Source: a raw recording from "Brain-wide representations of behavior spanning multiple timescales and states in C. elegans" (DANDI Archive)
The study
The authors record calcium in neurons across the head of freely crawling adult C. elegans while measuring locomotion and feeding, to ask how neurons represent behaviour, over which timescales, and how this depends on the animal's state.

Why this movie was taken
It is one of the recordings with a single heat pulse halfway through about 16 min. Young adult, NeuroPAL strain SWF702; a stage tracks the head. Spots are neuronal nuclei, not identified here. Left: GCaMP as recorded (brighter when calcium rises), turning with the head. Top right: the same, centred and rotated to hold the head roughly still. Bottom right: calcium-insensitive red nuclear markers, aligned alike; changes shared with it are motion or focus. The excerpt is volumes 775-874 of 1615, 100 frames about 0.6 s apart, 0 to 59.56 s. Infrared heat pulse at about 16 s (about 10 C for 1 s, gone within 3 s). Backward crawling recorded at 10.2-24.1, 34.9-39.1 and 56.6-59.6 s. Maximum depth projection, so overlapping nuclei merge; fast movement smears nuclei. Fixed contrast; bleaching uncorrected; view may be rotated or mirrored. Pixels 0.36 µm.

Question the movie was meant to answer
Does GCaMP brightness in any nuclei change, relative to the red markers, around the heat pulse or with changes in crawling direction, and when?

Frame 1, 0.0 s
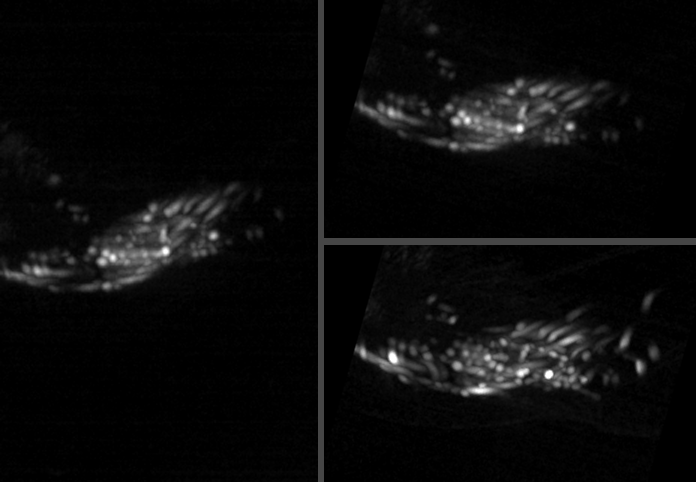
The head ganglia of a crawling worm form a compact circuit around the nerve ring, where sensory neurons, interneurons and head motor neurons meet and decide whether the body crawls forward or backs up. Nuclear GCaMP follows calcium in each cell, a slow proxy for its electrical activity. From other work, interneurons such as AVA, AVE and RIM are more active in reversals, AVB and RIB in forward crawling, and noxious heat reaches the circuit through thermosensors including AFD and FLP (PMC3308950, PMC12848616). The pulse at about 16 s will test how that balance shifts, but this worm is already reversing by then, so heat and reversal responses will overlap.

The recorded velocity, about 0.09 mm/s, means the worm is crawling forward now. Neurons crowd the central ganglia, with a smaller cluster toward the nose and a trailing string probably along the ventral side. Two places in the central ganglia carry much more GCaMP signal than their neighbours: a rear pair over weak red marker, and a front nucleus, just behind the nerve ring, over strong red marker. The rear pair's GCaMP is therefore high relative to red, while the front nucleus could be active or simply rich in sensor; a single frame cannot separate the two.

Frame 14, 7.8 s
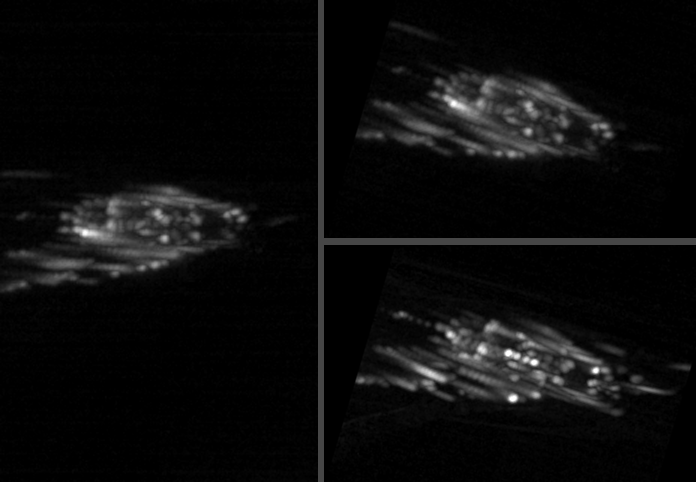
The worm swings its head from side to side, probably dorsoventral bends of forward crawling, since no reversal is recorded yet. The ganglia curve away from the trailing string at first, toward it by 3.6 s, away at 5.4 s and toward it again at 7.2 s, so a full bend takes roughly 4 to 5 s. From other work, head motor neurons such as SMD and RMD drive these bends by contracting opposing muscles in turn, helped by feedback from body curvature.

One neuron loses calcium meanwhile. The front nucleus behind the nerve ring is as bright as the rear pair up to 0.6 s, drops by about a third by 4.2 s and stays lower, while its strong red marker changes much less. The fall runs on across bends of both directions, so it looks like the tail of activity that began before the excerpt, perhaps in an earlier reversal. The rear pair stays the brightest throughout, which argues for a sustained calcium level or high sensor expression rather than bend-locked activity. The streaks at 7.8 s appear in the red markers too, so they reflect rapid head motion.

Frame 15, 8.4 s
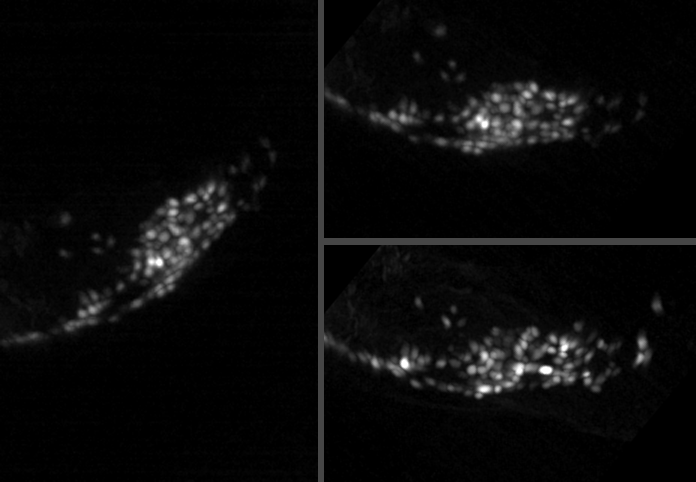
The worm has finished a fast head swing: the head, roughly straight and streaked by motion at 7.8 s, now points steeply to one side, with the ganglia and the trailing string forming one smooth arc. A turn of this size within a single volume fits a vigorous head bend, probably muscle on one side contracting while the other relaxes. It comes about 2 s before the recorded reversal, but one swing cannot be called preparation for it.

With the head briefly steady, individual neurons separate again. Two adjacent nuclei at the rear of the central ganglia still carry the strongest GCaMP signal, while the red markers there are only moderate. They match the bright spot in earlier views, so their high signal has outlasted several bends, as a tonically active or strongly expressing cell would show. The other neurons reappear in both channels, which reflects recovered sharpness rather than calcium. No reversal-linked rise is evident yet.

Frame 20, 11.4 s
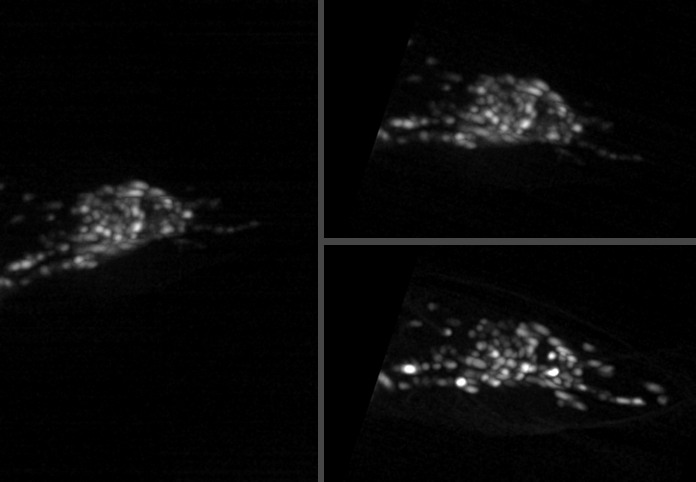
The worm switches from forward crawling to reversal: two neurons lose calcium and another begins to gain it. Until 9.6 s the head keeps turning in the direction of its last swing. From 10.8 s it rotates quickly back through its earlier orientation, as expected if the head is drawn back along its own track. The sideways smear of the trailing string at 10.8 s appears in both channels, so it reflects body motion.

The paired rear nuclei of the central ganglia stay brightest through 9.6 s, fade at 10.2 to 10.8 s, and by 11.4 s have lost about a third of their signal. Their red markers show no comparable loss, so strong sensor expression alone now looks unlikely. These cells are probably forward-active, behaving as AVB or RIB do in other work, and may be inhibited as the reversal circuit takes over. The front nucleus, at its lowest at 9.6 s, climbs from 10.2 s and is the brightest cell by 11.4 s over an unchanged strong red marker, so it is gaining calcium within about a second of recorded backing. The heat pulse has not come, so this switch is spontaneous.

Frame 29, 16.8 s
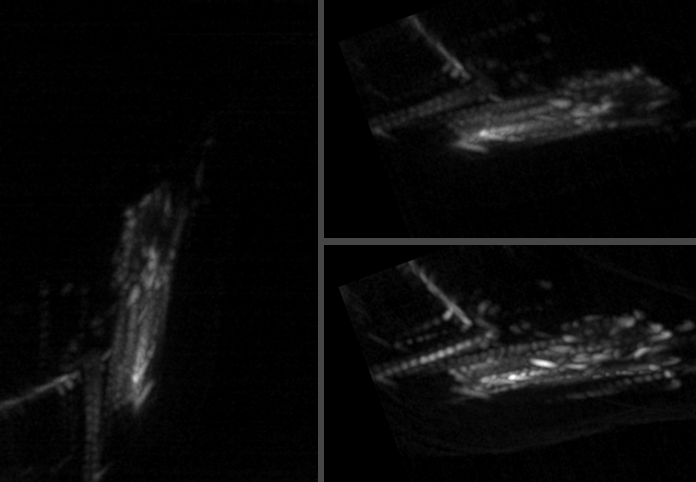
As the worm keeps backing up, the front neuron of the central ganglia fills with calcium. It already leads at 12.0 s and reaches the top of the display range by 13.2 s, staying there to 16.2 s, while its red marker shows no matching rise. The head bends one way, then the other, and back during this climb, so the signal follows the reversal rather than a particular bend, and it precedes the heat pulse. This is probably a reversal-active interneuron of the AVA, AVE or RIM kind. Others follow: a middle and a rear nucleus behind it brighten from about 14 s, as does a red-poor cell just ahead of the nerve ring, on the string side. Another anterior cell flares only at 12.0 to 13.2 s.

At 16.8 s, just after the pulse, the neurons streak in both channels along an abruptly changing path, which stage corrections could produce; the recorded backing speed does not increase. GCaMP across the head drops by about 12 per cent relative to red. The same dip follows the pulse in four other heated worms but not in an unheated one, so it is probably warming dimming the sensor rather than a fall in calcium. Blur hides any immediate calcium response.

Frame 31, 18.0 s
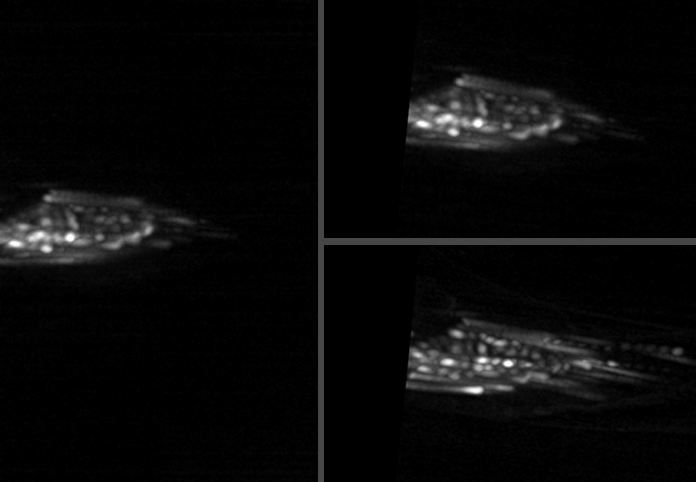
The worm keeps backing away after the heat pulse without speeding up: the recorded reversal speed averages 0.12 mm/s just before the heat, and 0.09 to 0.10 mm/s around and after it. The ganglia shift tailward until their rear leaves the field at 18.0 s, but as the speed is unchanged, delayed stage tracking probably accounts for much of this. The heat may still prolong the reversal.

The head is sharp at 17.4 s, giving the first clear look after the heat. Most nuclei look dimmer than before relative to red, as warm sensor would. Against that dimming, two small groups along one edge of the mid-central ganglia stand out. The front one holds the reversal neuron that filled earlier and, directly behind it, a cell with little red marker that was not distinct before the pulse. The other holds the middle spot and a neighbour, also newly bright and still bright at 18.0 s. These two additions are the best candidates for a heat response, though a head roll toward that edge could bring hidden cells into view and the reversal itself could recruit them. No ganglion-wide surge is evident, and no thermosensory neuron can be identified.

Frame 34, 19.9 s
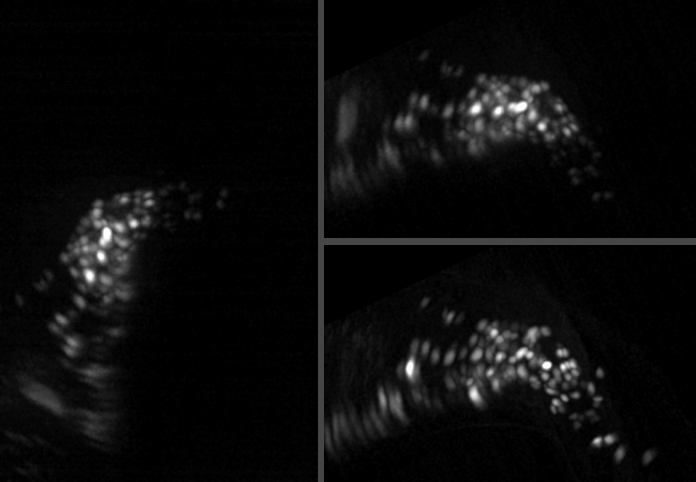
The reversal state is holding: the worm is still recorded as backing up, and its most active neurons keep their calcium high as the warmth fades. From 18.7 to 19.9 s, the head is sharp enough to follow three bright GCaMP spots, front, middle and rear, through the mid-central ganglia. The front one is elongated because the reversal neuron touches the red-poor cell first distinct after the heat. The reversal neuron overlies a strong red nucleus, but that red was just as strong when its GCaMP was low, so expression cannot explain its rise. The cells stay bright beyond the expected end of the heat, fitting sustained reversal drive, though slow GCaMP decay could prolong a heat response. The newly bright neighbour of the middle spot is no longer distinct at 19.3 s. A red-poor cell just ahead of the nerve ring, beside but separate from a very bright red nucleus, is also bright, two to three times its forward-crawling level.

Meanwhile the body curls strongly toward the string side and the trailing string smears sideways, fitting a deep bend during backing. The active cells now lie mid-ganglion, as do their red-marked neighbours, so their earlier edge position was probably a matter of head roll.

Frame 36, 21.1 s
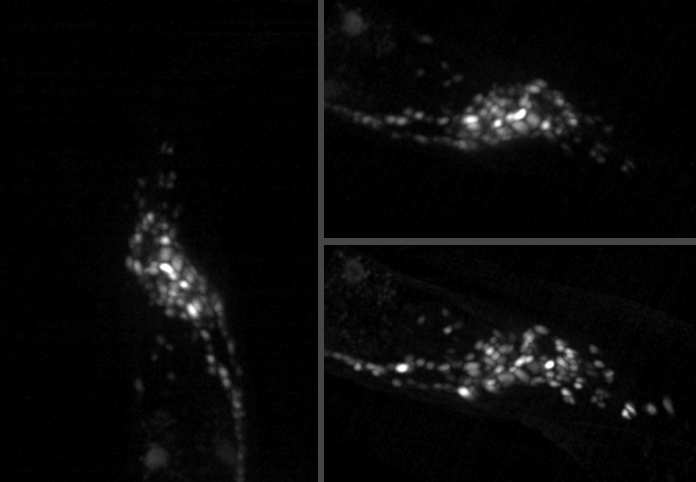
The worm keeps backing up while its body unbends, and the reversal-associated neurons stay active through the change in posture. The deep bend toward the string side is strongest at 20.5 s and opens by 21.1 s: the ganglia straighten, and the trailing string, no longer smeared, now curves slightly the opposite way behind them. This fits a reversal bend wave, which in other work travels from tail toward head as body-wall muscles on opposite sides contract in turn, though the tail is out of view.

At 21.1 s three bright GCaMP spots occupy the same relative places: the elongated front one, a smaller middle one and one at the rear. Surviving the bend makes them unlikely to be tuned to curvature. The front spot's red marker is no stronger than during forward crawling, so its high GCaMP reflects calcium rather than sensor abundance. The red-poor cell touching it also remains bright, as does the one ahead of the nerve ring. About 5 s after the pulse, this argues for sustained reversal activity, but cannot exclude a lingering heat contribution, least of all for the touching cell, which was not distinct before the heat. No new neuron clearly lights up.

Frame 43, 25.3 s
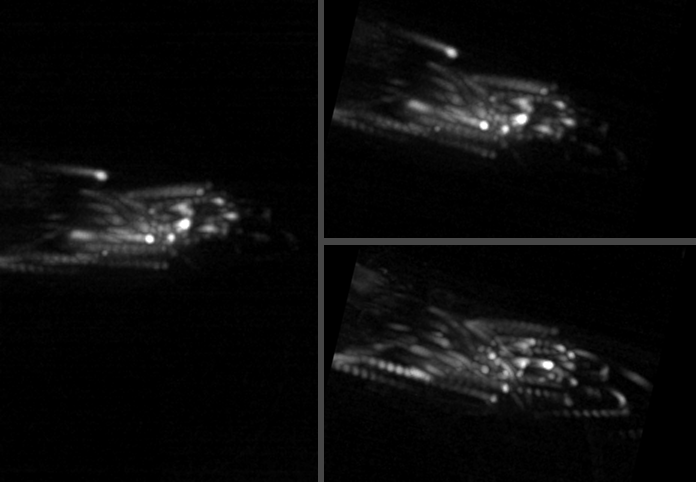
A cell behind the central ganglia, on the side away from the trailing string, lights up abruptly late in the reversal. It is a dim spot to 21.7 s, rises about sevenfold by 22.3 s, peaks at 22.9 to 24.1 s, and is already falling by 25.3 s, with almost no red marker at any time. The dim spot was there before, so this is a calcium rise rather than a source rotating into view. Its signal spreads into thin extensions, unlike the neuronal nuclei. It is possibly the head mesodermal cell, a non-neuronal cell with long processes that fires about every 50 s in the defecation cycle (PMC10349088). A similar posterior flash occurs in an unheated worm of this dataset, so heat need not be the cause. No pumping is recorded here.

The body bends away from the string and then straightens as the head swings. Recorded reversal ends at 24.1 s. The front and rear reversal-associated spots remain bright at 25.3 s despite streaking, so their calcium outlasts backing by about a second, from slow GCaMP decay or continued activity. The rear spot carries much more red marker than the forward-active pair, so it is a different cell.

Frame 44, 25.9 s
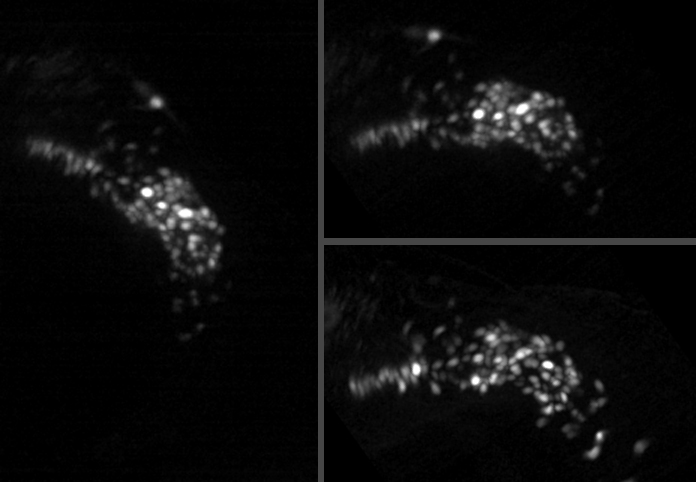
The worm comes out of the reversal into a steep head bend, probably the turn that sets a new heading. Its ganglia, nearly straight at 25.3 s, now arc toward the side carrying the trailing string, with the nose cluster hooked round furthest. If that string is ventral, this is a ventral bend; in other work, reversals often end in ventral turns driven by neurons such as SMDV and RIV, though none can be identified here.

The three reversal-associated GCaMP spots, front, middle and rear, stay bright about 1.8 s after recorded backing ended, now in sharp focus. Their calcium is therefore not simply switched off with direction; slow nuclear GCaMP decay or activity continuing into the turn could explain it. The rear spot is one nucleus over strong red marker, so it is not the red-poor forward-active pair returning. The red-poor cell touching the front spot is fading.

The posterior cell has lost about 40 per cent of its peak signal and still has almost no red. Faint extensions on either side, without matching red smear, are probably its processes. The many other nuclei reappear in both channels because motion has eased.

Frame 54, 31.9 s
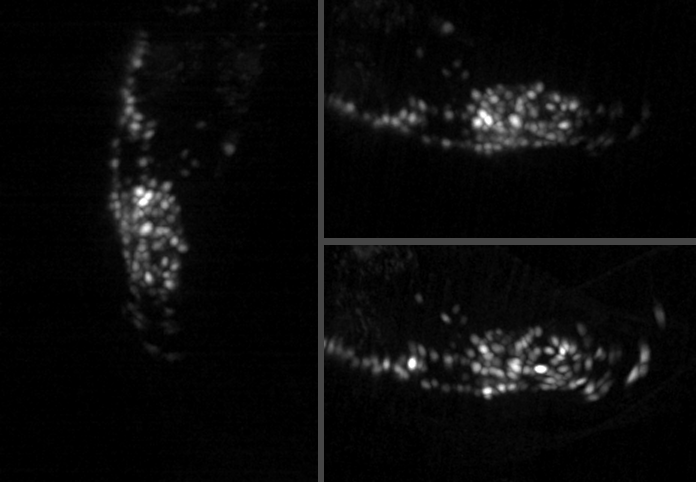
The worm is crawling forward again, and its forward-active neurons recover before its reversal neurons have let go. The steep bend toward the string side holds to 27.1 s and opens by 28.3 s. A shallower bend returns at 30.1 to 30.7 s and straightens by 31.9 s, at about the earlier bend rhythm.

Two red-poor nuclei reappear just in front of the rear spot at 28.3 s and regain nearly full GCaMP brightness by 29.5 s, about 5 s after backing ended. Their place and weak red marker match the pair that faded when the reversal began, so the forward-active cells have recovered. The middle spot fades by 28.3 s. The front spot, linked to the reversal, stays near its peak to about 28 s and then declines slowly, ranking below the pair by 31.9 s; the rear spot is only beginning to fade. For a few seconds both sets of cells therefore look bright together, as slow calcium or sensor decay would produce.

The posterior cell has fallen to a third of its peak by 27.1 s and is dim by 31.9 s while remaining in place, so its calcium transient lasted several seconds, with a half-decay of about 2 to 3 s from its last bright frames.

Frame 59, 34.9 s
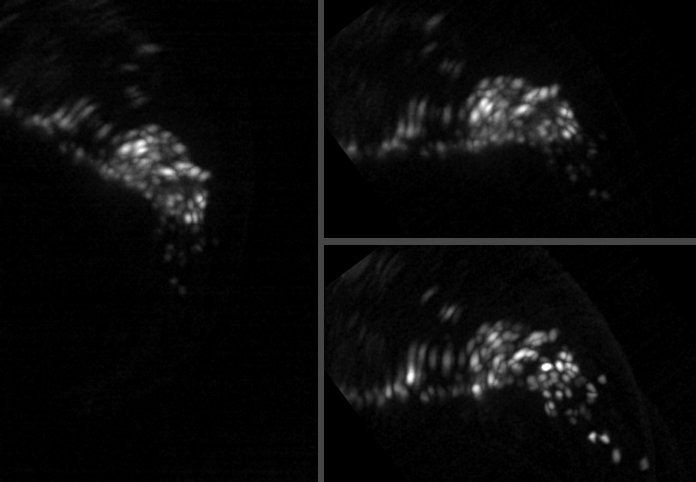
The worm keeps crawling forward until it reaches its next recorded reversal at 34.9 s, and its neurons hold the forward pattern up to that edge. The red-poor pair stays the brightest in the GCaMP view through every forward frame, despite changing head orientation. The reversal-linked cells keep draining: the front spot is about a quarter below its peak by 33.7 to 34.3 s, and the rear spot beside the pair loses a similar share. This strengthens the case that the pair is forward-active and recovered after backing. At 34.9 s it has dipped slightly but is still bright although streaked, so any loss like that at the first reversal has not clearly begun.

The nose, curved slightly away from the trailing string at 31.9 s, crosses over by 33.1 s and bends steeply toward it by 34.9 s. A nucleus-poor band just ahead of the front spot, seen in both channels in many of the sharper frames, is probably the nerve ring.

The posterior cell fades to its baseline and does not fire again. No reversal-linked rise is convincing; the elongated bright patch near the front at 34.9 s is the front spot, only slightly brighter than a moment before.

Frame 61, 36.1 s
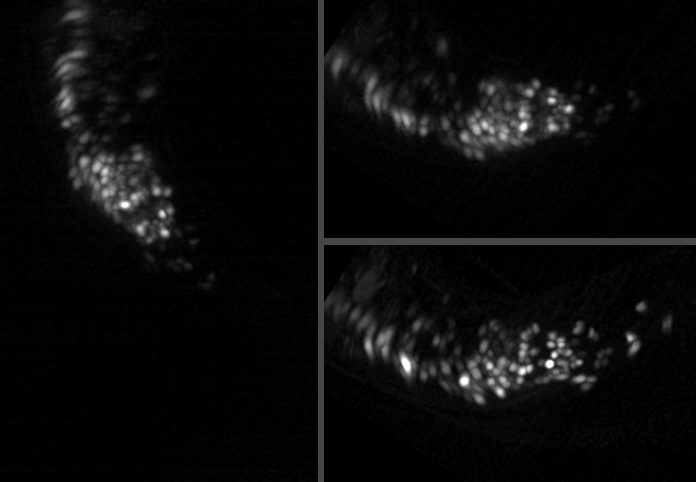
The worm enters its second reversal, and its neural activity begins to tip from the forward pattern to the backward one, much as at the first. The red-poor rear pair still stands out at 34.9 s, is rivalled by the front spot at 35.5 s, and has lost about a quarter of its signal by 36.1 s. The front spot, linked to the first reversal, becomes the brightest cell in the GCaMP view while the strong red nucleus it overlies changes little. This probably reflects reversal interneurons gaining calcium as forward-active cells lose it. Because the switch recurs about 20 s after the pulse, reversal alone, without heat, can explain this front-cell activity.

Cells ahead of the nerve-ring gap change too. The red-poor one beside the brightest red nucleus doubles by 36.1 s, as it rose in the first reversal, and an anterior cell that flared early in that reversal flares again at 35.5 s.

The steep bend toward the string side opens by 35.5 s, and by 36.1 s the nose curves the other way. Such rapid unbending could shift or overlap nuclei, so the rear loss needs confirmation in later frames.

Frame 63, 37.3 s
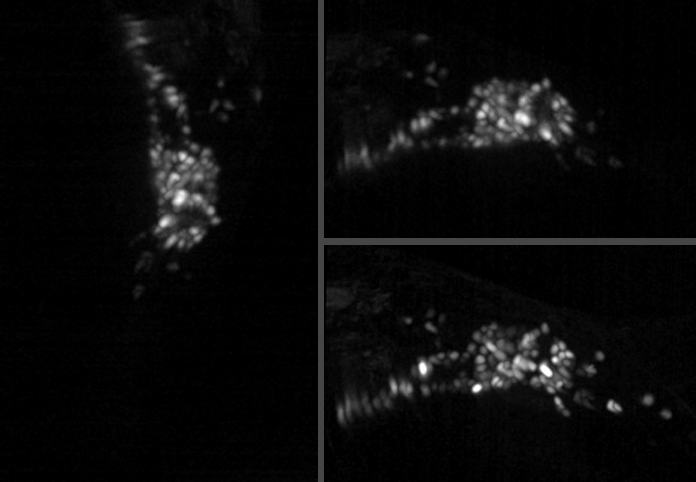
The worm keeps reversing, and its neurons settle further into the backward pattern. The red-poor rear pair, whose loss I wanted confirmed, falls further at 36.7 and 37.3 s, both fairly sharp, to about 60 per cent of its forward level. The nucleus that remains fairly bright at the rear has much stronger red marker and is the rear reversal spot, not a member of the pair. Two reversals have now coincided with the pair's decline, supporting a forward-active identity. The front spot remains the strongest in the GCaMP view and becomes broader and elongated by 37.3 s, much as in the first reversal, though neighbours with red marker merge with it there. The red-poor cell that follows the first two reversals, just ahead of the nerve-ring gap, climbs to about three times its level at 34.3 s; it lies beside the strongest red nucleus but is separate from it.

The head straightens by 36.7 s, then arcs toward the string side by 37.3 s, fitting a bend wave during backing. The gap nearly disappears and returns in both channels while the string separates into two strands, so head roll probably contributes. The posterior transient does not recur.

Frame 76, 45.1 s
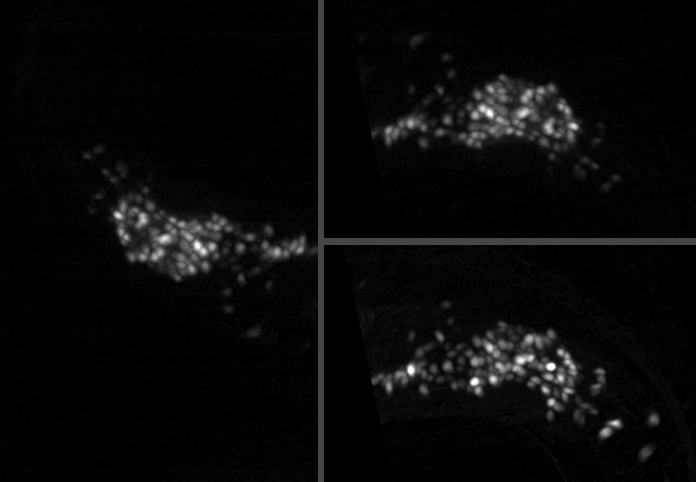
The worm ends its second reversal with a sharp turn onto a new heading, then its neurons drift back to the forward pattern. Backing stops at 39.1 s. The head is arced toward the string side by 39.7 s, bends steeply that way to 40.9 s and straightens by 42.7 s, having swung well over a right angle since 38.5 s. Both reversals have now ended in a bend to the same side, as expected for post-reversal ventral turns if the string is ventral.

The middle and rear reversal spots brighten again and peak at 39.7 to 40.3 s, so all three spots recur without heat. The red-poor cell touching the front spot after the pulse does not. The cell ahead of the nerve-ring gap peaks at 39.7 s, during the turn. The front spot keeps high GCaMP signal through the turn to about 43 s, then weakens. The red-poor forward pair starts back at 41.5 s, is bright by 42.7 s, and one of its nuclei leads by 45.1 s. This lag of several seconds resembles the first recovery, so it probably reflects slow calcium decay or drive carried through the turn. The posterior transient does not recur, so it is not a regular feature of ending a reversal.

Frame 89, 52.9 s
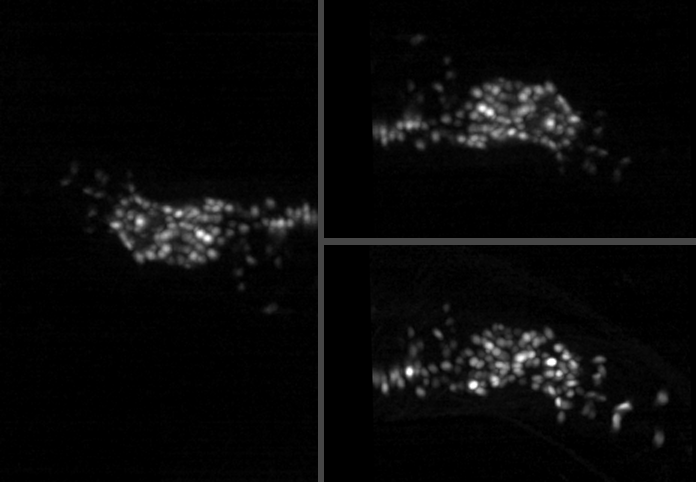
The worm settles into steady forward crawling, and its neurons hold the forward pattern. The head straightens or bends slightly away from the string side at 46.9 to 48.7 and 51.1 to 51.7 s, with bends toward it at 46.3, 49.3 to 50.5 and 52.9 s. That cycle of about 4 s is close to the earlier rhythm, so the post-reversal turn has given way to regular undulation.

At 45.1 s one rear nucleus led; by 46.9 s the adjacent red-poor pair is clearly the brightest in the GCaMP view and stays so through opposite bends to 52.9 s. This completes a second recovery and again favours a sustained forward-active state over tuning to head bending. The front spot sinks further, to about half its reversal brightness, despite the strong red nuclei there, supporting low calcium rather than loss of focus.

The red-poor cell ahead of the nerve-ring gap does not fall all the way after the second reversal, and from about 51 s it climbs again, to stand out by 52.9 s while the worm still crawls forward. It lies beside the strongest red nucleus but is distinct from it, so this looks like real calcium. The posterior transient has not returned.

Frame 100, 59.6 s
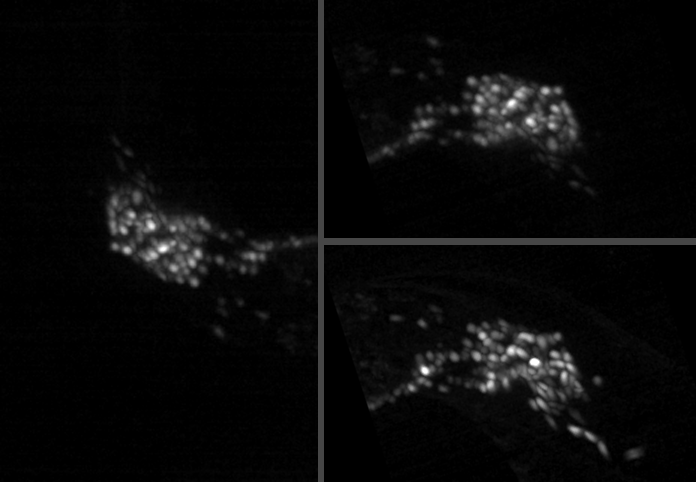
The worm makes a third switch from forward crawling to reversal, and its neurons again tip toward the backward pattern, long after the heat has gone. The red-poor rear pair leads the GCaMP view to 54.1 s, slips at 54.7 s and is unremarkable by 55.3 s, about a second before recorded backing begins at 56.6 s, then keeps falling. The red-poor cell ahead of the nerve-ring gap climbs in parallel and is brightest of all at 54.7 to 55.3 s, also before backing, and stays high. The balance between the two patterns can therefore shift before direction does, although head roll and the averaging of recorded speed affect this timing.

The anterior cell that flared early in the first two reversals flares again at 56.6 to 57.8 s. The front spot rises from 57.2 s and is the brightest cell by 59.0 to 59.6 s, over the same strong red nucleus as in both earlier reversals, as the head bends toward the string side. The middle and rear spots, slower in both earlier reversals, have not visibly risen.

Across the excerpt, the clearest changes follow crawling direction; the red-poor cell touching the front spot, distinct only after the heat, is the main exception. The posterior transient never recurs.

